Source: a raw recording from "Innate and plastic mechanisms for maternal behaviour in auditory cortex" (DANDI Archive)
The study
The authors imaged calcium in excitatory or inhibitory neurons of the auditory cortex of female mice while playing tones, recorded pup distress calls and tempo-morphed calls. They ask how much of the cortex's sensitivity to pup calls is innate, and how experience with pups and oxytocin shape it. 'Prototypical' calls have the most common interval between syllables.

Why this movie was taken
It is one of many recordings made to compare sound responses across stages of co-housing (baseline, first retrieval, 5 days). NV33 (C57BL/6) was a virgin female housed with a mother and litter, tested for pup retrieval every 12 h; here she had just begun to retrieve. In vivo two-photon imaging, one grey panel: a calcium indicator (not named) in inhibitory neurons brightens as calcium rises with firing. Prototypical and non-prototypical pup calls were played (the session name lists j1a, j8a, j3a), but sound times are not stored, so changes cannot be matched to calls. Frames are 0.256 s apart; 230 frames, 0 to 58.62 s, cut from raw frames 109-342 of 1220. A 5-frame (1.3 s) running mean and spatial smoothing blur fast events; fine flicker is photon noise. Motion and bleaching are uncorrected, contrast is fixed, scale is unrecorded, and the picture may be rotated or mirrored. The clip was not chosen for its content and may be uneventful.

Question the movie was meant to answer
Do inhibitory neurons in this field change in brightness during the recording, and if so which ones, when, for how long, and together or separately?

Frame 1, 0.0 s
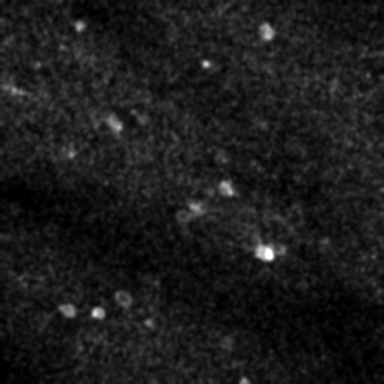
These are inhibitory neurons of the auditory cortex, the GABA-releasing minority that sets when, how strongly and how selectively the excitatory neurons around them respond to sound. When an interneuron fires, calcium enters through voltage-gated channels and its indicator brightens; clearance and indicator kinetics outlast the spikes, so each signal is a slow trace of firing. The experiment asks whether pup calls recruit these cells, and whether the response changes as a virgin female begins to retrieve pups, perhaps because inhibition is retuned to the calls.

About a dozen somata stand out, scattered as expected for a sparse class, among dim neuropil that probably contains their dendrites and axons. One cell in the lower cluster is a ring with a dark centre, as when the indicator stays in the cytoplasm and out of the nucleus, a common sign of a healthy cell. A short bright streak far from that cluster is probably a neurite. The brightest spot lies against a dimmer partner, apparently two abutting somata, with faint signal beside them.

A single frame cannot separate firing from indicator level or focal depth, so the brightest cell may be active or merely well labelled. These levels are the starting point; only later departures from them can show activity.

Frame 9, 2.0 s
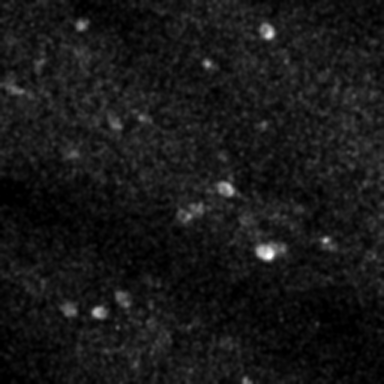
The clearest candidate for activity is a small structure beside the brightest cell group, which roughly doubles from near background to a distinct spot within about a second and stays bright. Firing could load it with calcium, and the averaging would smear a sharper onset. However, a dim, broader body also emerges next to it, which suggests that tissue is entering the focal plane.

Other cells favour that second reading. Two somata, in the middle and near the upper edge, become clearer rings, while the earlier ring in the lower cluster fills in. A cell beside that cluster dims, a small spot there weakens, fine processes by the brightest group fade, and a soma near the isolated neurite loses about a third of its signal. Calcium alone would not readily redraw so many outlines, so a small axial shift of the brain, probably from movement, is likely. No coordinated recruitment of interneurons is evident.

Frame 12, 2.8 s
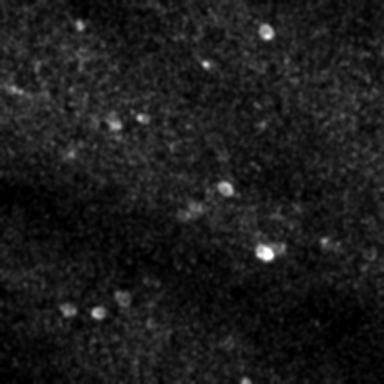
Two neighbouring interneurons near the isolated neurite are now the best candidates for activity. Both brighten steadily over about 0.8 s, by well over half, the smaller one from a faint smudge to a compact spot with a dimmer flank. A compact soma near them and the neuropil on that side rise by about a quarter at the same time. Firing in several of these cells could do this, with the averaging stretching a faster calcium rise, and shared input would explain the timing; neuropil brightening in step is harder to get from a small shift of the tissue.

Tissue movement still contributes, because the smaller cell also changes shape, the paired cells in the middle blur, the soma in the upper corner narrows and a cell in the lower cluster regains a ring outline. The small spot beyond the brightest group dips only slightly. The brightest cell changes modestly, though its centre is at the top of the display range and says little. The rise is therefore strongest in a local group.

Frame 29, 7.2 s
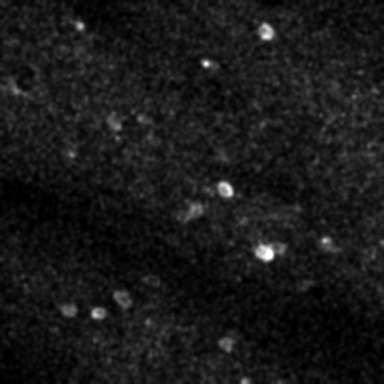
The smaller interneuron of the pair near the isolated neurite completes the most transient-like event so far. It peaks at about 3.6 s at nearly three times its resting level, fades through 5 s with a shoulder near 5.4 s, and is near background by 7.2 s: a quick rise and slower, two-step fall that suit two bouts of firing followed by calcium clearance. Its larger neighbour and the compact soma peak with it but are back to their earlier levels by about 5 s. The surrounding neuropil swells by about half and subsides over the same time, so shared local input is plausible, though a sound cannot be assigned.

Slow tissue drift continues underneath. The middle soma brightens, a soma near the lower edge gradually gains a clear outline, a faint ring appears above the lower cluster, and a round dark area, perhaps an unlabelled cell body or small vessel, emerges beside the neurite. These slower, lasting changes suggest a changing focal plane rather than firing; the second-long joint rise stands out from them. The brightest cell stays fairly steady, so any activity is mainly local.

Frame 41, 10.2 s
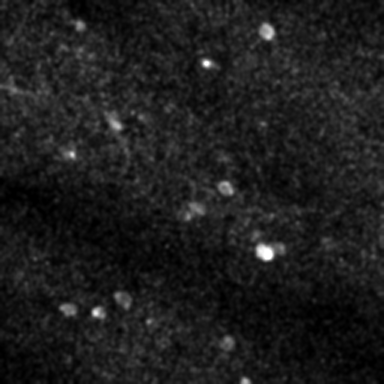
A joint rise builds on the neurite side as the focal plane shifts. The larger cell of the earlier pair brightens by more than half after about 9 s, the compact soma near it climbs from about 8.7 s to half as bright again, and the nearby neuropil and a small soma near the upper edge strengthen with them. The smaller cell of the pair stays dim, so it is not part of this event. Renewed shared input could drive the others. But the larger cell also narrows into a slanted body, and a thin, curved process, probably a dendrite, appears below it. Calcium entry could light up that dendrite, but so could tissue sliding into focus.

Other structures do slide. The neurite sharpens into a line as the dark area beside it disappears, the faint ring above the lower cluster vanishes, and one of the paired middle cells becomes a ring, then loses it. The lower-edge soma peaks near 8 s and begins to fade, the bright middle soma dims to a ring late on, and the small spot beyond the brightest group fades after 8.7 s; either could be calcium decay, but that spot's repeated coming and going favours focus. The brightest cell holds steady, so nothing indicates population-wide recruitment.

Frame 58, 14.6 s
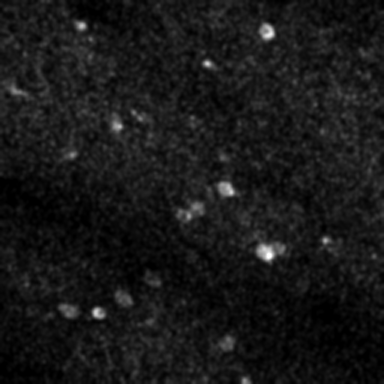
A brief swell of neuropil at about 13–14 s is the main event: across the upper field it brightens by about a third to peak near 13.8 s, and the larger cell of the earlier pair, the neurite and the two larger somata at the upper edge rise and fall with it. That breadth suits shared input or an arousal-linked rise in activity. The larger cell fully regains its 10 s level, although its thin process is gone. The compact soma takes no clear part: it dims from about 10.5 s, is low by 12–13 s and recovers little. Its climb from 8.7 s and this fall last about 1–2 s as averaged, as expected from a short burst followed by calcium clearance.

A slower dip and recovery points to tissue leaving and re-entering focus. The middle soma falls to nearly half by 12.5 s and returns by about 14 s, the lower-edge soma follows the same course, and the spot beyond the brightest group reappears near the end, as it has before. The faint soma above the lower cluster returns from about 13 s. The middle soma ends brighter than it began, so firing may add to its recovery. The brightest cell persists.

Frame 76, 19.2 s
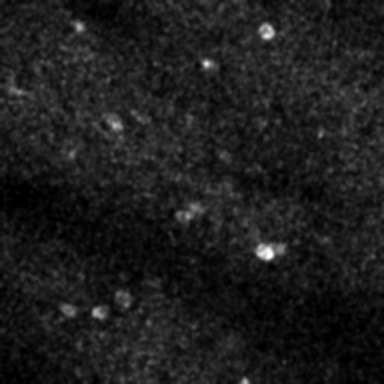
The middle soma, among the brightest cells at 14.6 s, almost vanishes. It stays bright until about 16 s, dims by 16.9 s, is a faint outline by 17.7 s and only a diffuse patch at 19.2 s. A fall over about 2 s could be calcium clearance after firing stops. However, it sinks below the ring seen near the start, and the lower-edge soma and the spot beyond the brightest group fade over the same few seconds while a small speck, perhaps a process, appears from 16.9 s. Its body has probably left the focal plane, which weakens my suggestion that firing added to its recovery.

As the middle soma goes, one of the two touching cells beside it becomes a crisp ring, about a third brighter for a second or so around 18 s, while its partner does not. A short burst could do this, or that cell may lie nearer the new plane.

By 19.2 s a new rise has begun: the larger neurite-side cell regains over half its signal within about 0.8 s, and neuropil in the upper and lower field brightens too. So wide a gain, while the middle soma stays lost, suits shared input better than a return to focus. The brightest cell persists.

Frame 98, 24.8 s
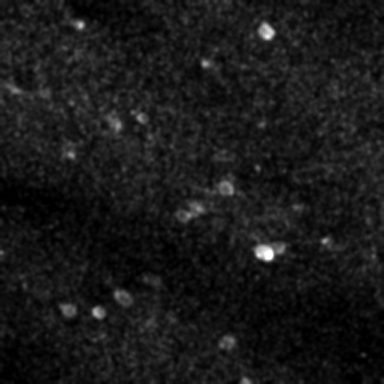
A wide rise comes first. Neuropil peaks at 20.0 s across the field, by over a third, and the larger cell of the earlier pair and the small upper soma peak with it before fading by about 22 s. The middle soma is still lost then, so this is not a return to focus; shared or arousal-linked input is plausible. The larger upper soma climbs more slowly, by about 60% from 18.4 s to a peak near 22.5 s, and then declines, the longest single-cell swell so far.

The cortex then probably slides back toward its earlier plane. The faint soma above the lower cluster brightens briefly at 22.5 s with a spot beside that cluster, the lower-edge soma and the spot beyond the brightest group return by 23 s, and the middle soma grows from a smudge at 22 s into a ring, while the speck weakens. This exchange supports the view that the middle soma left focus rather than stopped firing.

During the return, the smaller cell of the early pair doubles to a peak at 24.3 s and begins to fall. Firing is plausible because it has flared before, though it now coincides with the shift. Its larger neighbour and the compact soma only regain ordinary levels, so this is not a firm joint event.

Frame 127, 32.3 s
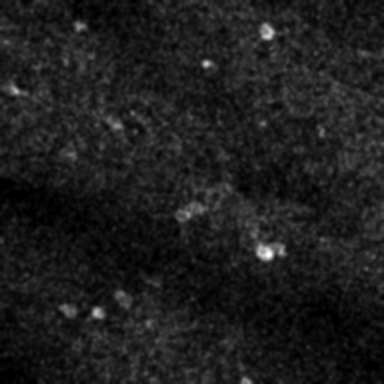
One of the two touching interneurons in the middle gives the clearest single-cell event: its cytoplasmic ring nearly doubles from 26 s to a peak at 27.1 s and is close to its earlier level by 27.9 s, while its partner does not rise. It is the same cell that flared more weakly near 18 s. A short burst could raise calcium in this cell alone, but the fall is abrupt and the tissue is moving, so a quick pass through focus remains possible.

The cortex probably slides away from its earlier imaging plane at the same time. The middle soma thins from a clear ring to fragments between 26 and 29 s, the lower-edge soma and the spot beyond the brightest group fade over the same period, and a small elongated structure, probably a process, emerges by 28.7 s and stays. This second exchange strengthens the case for focus over a synchronized fall in firing.

On the neurite side, the smaller cell of the early pair is back to baseline by about 25.6 s, as after a short burst, and the compact soma peaks modestly near 26 s and fades by 27.4 s. The brightest cell dims slowly by about a quarter into 31–32 s and looks more ring-like, as a new optical section could make it.

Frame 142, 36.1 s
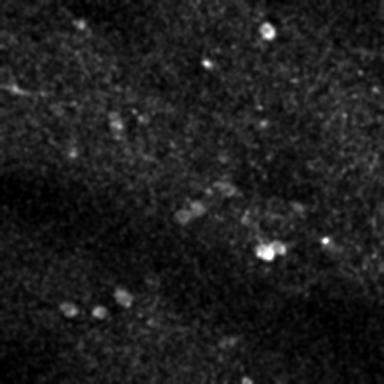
One of the two touching interneurons in the middle of the field flares again, much as it did near 27 s. Its cytoplasmic ring brightens sharply by 32.8 s, peaks near 33.0 s at about twice its resting level, stays bright at 33.5 s and is dim by 34.3 s, while the cell touching it does not flare with it. A brief burst is plausible, and repetition in the same cell strengthens that a little. However, the averaging would stretch even a momentary flash to about this length, the fall shows no slow clearance tail, and the brightest cell's dimmer partner brightens and fades with it, so a quick movement through focus remains possible.

Neuropil is raised from about 32 to 36 s, especially away from the neurite, and the larger upper soma climbs with it. The cortex then probably slides back toward its earlier plane. The elongated process fades, and the spot beyond the brightest group returns from 34.8 s and becomes intense by 36.1 s. Meanwhile the pair and a lower-cluster soma look fuller, and a faint patch emerges near the lower edge. This third exchange favours focus, although the spot's strong brightening could include calcium entry. No strong recruitment of the whole field is evident.

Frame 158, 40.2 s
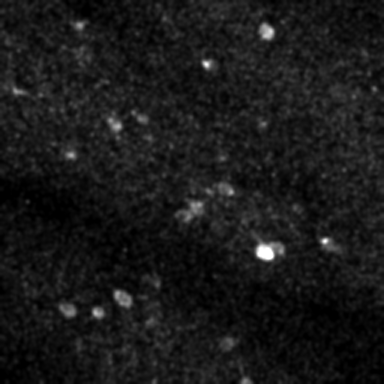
Two interneurons on the neurite side, the larger cell of the earlier pair and the compact soma near it, give one of the clearest shared candidates for firing. Both are modest until about 38.1 s, brighten together by 38.9 s, peak at 39.4 s at well over half above their resting level, and have partly faded by 40.2 s. Nearby neuropil brightens too. A ring-shaped cell of the lower cluster reaches its own strongest level so far at the same moment, about half again as bright as at 38 s, although its two neighbours change little. Shared input therefore reaches beyond the neurite side, but selectively: the smaller early-pair cell fades and shows only a small return as the others dim.

Focus is a weaker rival than before. The spot beyond the brightest group, the strongest sign of the focal plane, peaks near 36.6 s and again near 39.7 s, and the lower-edge soma stays visible, so the earlier plane is largely held. The brightest cell's partner does fade to a thin ring and a small upper soma dips around 38 s, so small shifts remain. Most somata do not join, which argues against population-wide recruitment.

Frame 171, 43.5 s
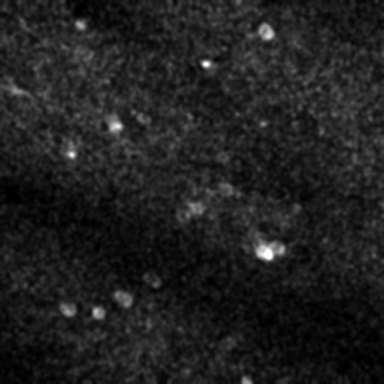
The cortex probably slides away from its earlier imaging plane again, and then a new rise begins. The spot beyond the brightest group fades from about 41 s and is nearly gone by 43 s; the lower-edge soma and middle soma weaken over the same period, as in earlier shifts. One of the touching middle cells, raised until about 41.5 s, drops abruptly near 42.5 s, either by leaving focus or because firing ended. A faint cell above the lower cluster shows a ring outline, and the brightest cell dims slightly as its partner becomes clearer.

The larger cell of the earlier pair and the compact soma dip around 41 s, recover by 42 s, then step up by about a quarter between 43.3 and 43.5 s. The small upper soma, both touching-pair neighbourhoods of neuropil and the upper and lower neuropil start up in that same step, while the lower cluster has barely moved and the smaller early-pair cell is only beginning to rise. A common input arriving across the field is the simplest reading. The thin process seen near 10 s briefly reappears below the larger cell around 42 s, so focus may contribute there.

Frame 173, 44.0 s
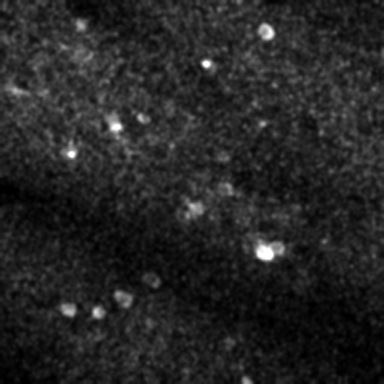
Interneurons and neuropil across most of the field now brighten together, the broadest and strongest rise so far. In half a second the larger cell of the earlier pair and the compact soma gain another quarter to 40%, and the smaller cell of that pair gains about 60%, starting a little later. The two somata at the upper edge, the small upper soma, one touching middle cell, the brightest cell and one soma of the lower cluster rise with them; the other lower-cluster cells rise only slightly. Neuropil on the neurite side is well over half above its level at 43.3 s, and it is raised above and below the dark band. Shared input or an arousal-linked change could recruit many cells at once, though how strongly differs between them.

Focus explains this poorly. Earlier slides back near 23 and 35 s redrew outlines without such widespread brightening, and the darkest tissue hardly brightens, so it is not simply more light reaching the detector. The middle soma has begun to return, so some shift is under way. The process below the larger cell shows again, either a dendrite taking up calcium or one in the plane. The running mean blurs the order of the onsets.

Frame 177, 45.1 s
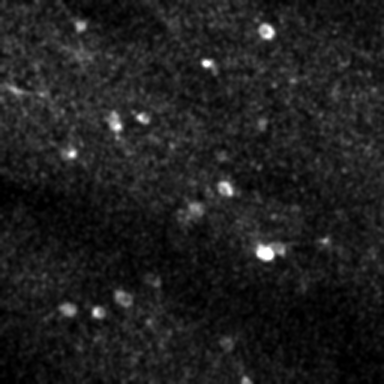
The field-wide rise peaks and starts to subside. Neuropil, the larger cell of the earlier pair, the compact soma, the small and larger upper somata, the brightest cell and the responsive lower-cluster soma all reach their maximum between about 44.0 and 44.8 s, and neuropil loses nearly a third by 45.1 s. The smaller pair cell peaks with them at 44.5–44.8 s, at more than twice its resting level, and has begun to fall. Its near-coincident peak supports its part in the common event. Brisk rise, common peak and slower fall in the somata suit a shared bout of firing followed by calcium clearance.

The cortex probably slides back toward its earlier imaging plane at the same time. The middle soma grows from a faint outline into a bright ring and keeps brightening while the other cells fall, the spot beyond the brightest group returns and the lower-edge soma rounds up, much as they did before 24.8 s. The small upper soma also shows a short process, either a dendrite filled with calcium or one entering the plane. So two processes overlap here: a transient shared by much of the field, and a slower return to focus.

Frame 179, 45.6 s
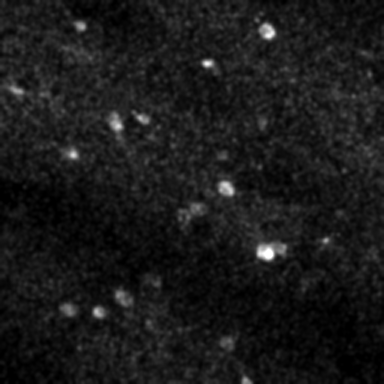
The shared transient ebbs across the field. The larger early-pair cell, the compact soma and the smaller pair cell all lose about a fifth to a quarter in half a second, and so do the small upper soma, one touching middle cell and the lower-cluster soma that had risen with them; neuropil on the neurite side is nearly back to its level before the rise. Neuropil falling earlier than the somata suits calcium clearing after a common bout of input, with soma signals trailing behind it.

Some movement continues: the smaller pair cell flattens and the neurite shortens. A faint process still trails below the larger cell as its soma dims; because calcium usually clears faster from thin dendrites than from somata, this is probably a dendrite in focus rather than a lingering calcium signal. The middle soma fills in and stays bright while everything else falls, so its brightness follows the focal plane more than the shared event, and the general dimming is not a loss of light.

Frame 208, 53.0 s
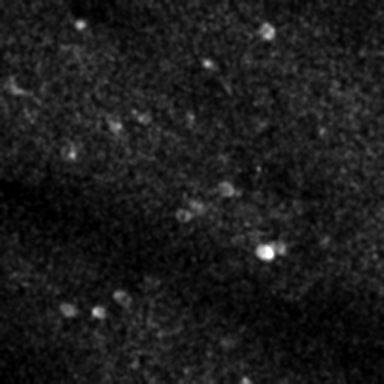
The larger cell of the earlier pair and the compact soma rise and fall together once more. Both finish their decline by 46.8 s, rebound by 48–49 s as the nearby neuropil brightens slightly, and are weak again by 50.4 s. Brief shared input could drive this; it is much smaller and more local than the rise near 44 s. The smaller cell of the early pair stays dim, so it joins only some of these events. A process shows again below the larger cell at 49.1 s, so focus may contribute, although the middle soma and the lower-edge soma are still clear and the plane seems largely held until then.

The cortex then probably slides away from its earlier plane. The lower-edge soma fades from about 49 s, the middle soma from about 50 s and the spot beyond the brightest group from about 51 s, a staggered loss that could reflect different depths. Meanwhile one touching middle cell becomes a ring, the neurite shows a branch, and a thin process appears near the small upper soma. The compact soma recovers partly by 53.0 s, during this shift, so that rise is ambiguous. The brightest cell persists.

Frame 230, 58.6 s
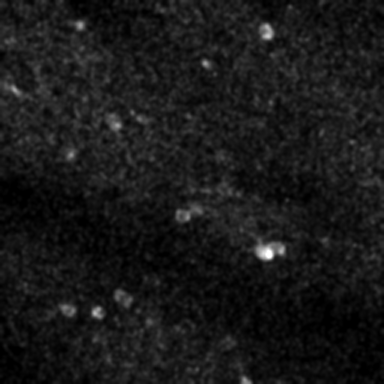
The larger interneuron of the earlier pair gives a late candidate burst. It brightens by 54.0 s, peaks near 54.8 s, dips and rises again near 57 s, and is dim by 58.6 s, as repeated firing followed by calcium clearance would produce. The compact soma only partly follows, dipping at 54.0 s, recovering by 55 s and then weakening, while the smaller pair cell fades. The second peak is shared: around 57 s the small and larger upper somata, one touching middle cell, one lower-cluster soma and neuropil in several parts of the field brighten together for about a second and then fall. The middle soma, almost gone by 55.8 s, does not return with them, so common input is more likely than a return to focus.

Focus still changes underneath: the middle soma fades from a ring to almost nothing, and the brightest cell's partner becomes a ring.

Across the clip, a few neurite-side interneurons are the most frequent candidates for activity, for about one to two seconds at a time. Once, near 44 s, most of the field brightened together, with weaker shared rises near 20 and 57 s. No response can be tied to a call.

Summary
GABA-releasing interneurons shape when and how selectively auditory cortex responds to sound; here calcium entry during firing brightens their indicator. Over 58.6 s the strongest event was a shared one: between 43.3 and 44.8 s neuropil on the neurite side rose by about three quarters, and most somata, from the upper edge to one cell of the lower cluster, brightened with it and fell by about 46 s. Weaker shared swells came near 3.5, 10, 13.8, 20 and 57 s. Single cells also flared. The smaller of an early pair peaked at 3.6, 24.3 and 44.5 s. One of two touching middle cells flared near 18, 27.1 and 33.0 s without its partner. The larger pair cell and a compact soma rose together at 3.5, 10, 39.4, 44.5 and 48.5 s, and the larger cell alone near 20 s.

Beneath them, the cortex probably moved repeatedly through focus. The spot beyond the brightest group and the lower-edge soma were clear near 8, 15, 24, 37–40 and 46–50 s and faint near 12, 18–21, 28–34, 43 and after 53 s. The middle soma followed the same course, but returned only weakly near 24 s and hardly at 37 s. Fine texture between the cells changed along with them.

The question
The movie answers most of it. Inhibitory neurons do change brightness, mostly for about one to two seconds as seen through the 1.3 s averaging, sometimes singly and sometimes together. The best evidence for shared activity is near 44 s, when cells and neuropil rose within about a second; earlier returns to focus near 23 and 35 s brought no such brightening, and the darkest tissue hardly changed. The rises of the larger cell and compact soma at 39.4 and 48.5 s came while the focal plane was fairly stable, so firing is likelier than movement. The smaller cell's event at 2–7 s is the most transient-like. The slow changes of the middle soma, lower-edge soma and spot look like focus. Movement was not corrected, so individual small events stay unproven, and part of the brightest cell is clipped. Without sound times nothing here shows a response to pup calls or an effect of retrieval experience.

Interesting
1. *A field-wide rise near 44 s.* Many interneurons and neuropil rose together as the focal plane began to return. Brief whisking twitches, spontaneous or triggered by sound, come with pupil dilation and are represented in mouse auditory cortex (PMC13326863), so either a sound or an arousal twitch could produce both; that is a guess. That the rise was widespread is secure. Film the face and pupil, and record sound times.

2. *Recurrent tissue movement.* Returns to focus are irregular, about 7–13 s apart. That is compatible with vasomotion, studied at 0.05–0.25 Hz in awake mouse brain (PMC12361817), but body movement would do as well. The recurrence is fairly secure, its cause a guess. Image arterioles and a calcium-independent label.

3. *A possible local pair.* The larger cell and compact soma stay correlated even when 42–47 s is left out (about 0.66). The larger cell also tracks the neuropil, so shared input is the simplest explanation; electrical coupling, found in about a fifth of nearby interneuron pairs in cortical layer 5 (PMC5511827), is another. Confidence is moderate for the joint rises and low for coupling. Test with paired recordings.

4. *The flaring ring.* One touching cell repeats brief rises while its partner stays flat. Firing in one cell is plausible, but the abrupt falls, mostly while the plane is away from its usual depth, leave focus open. Multi-plane imaging would separate depth from firing.

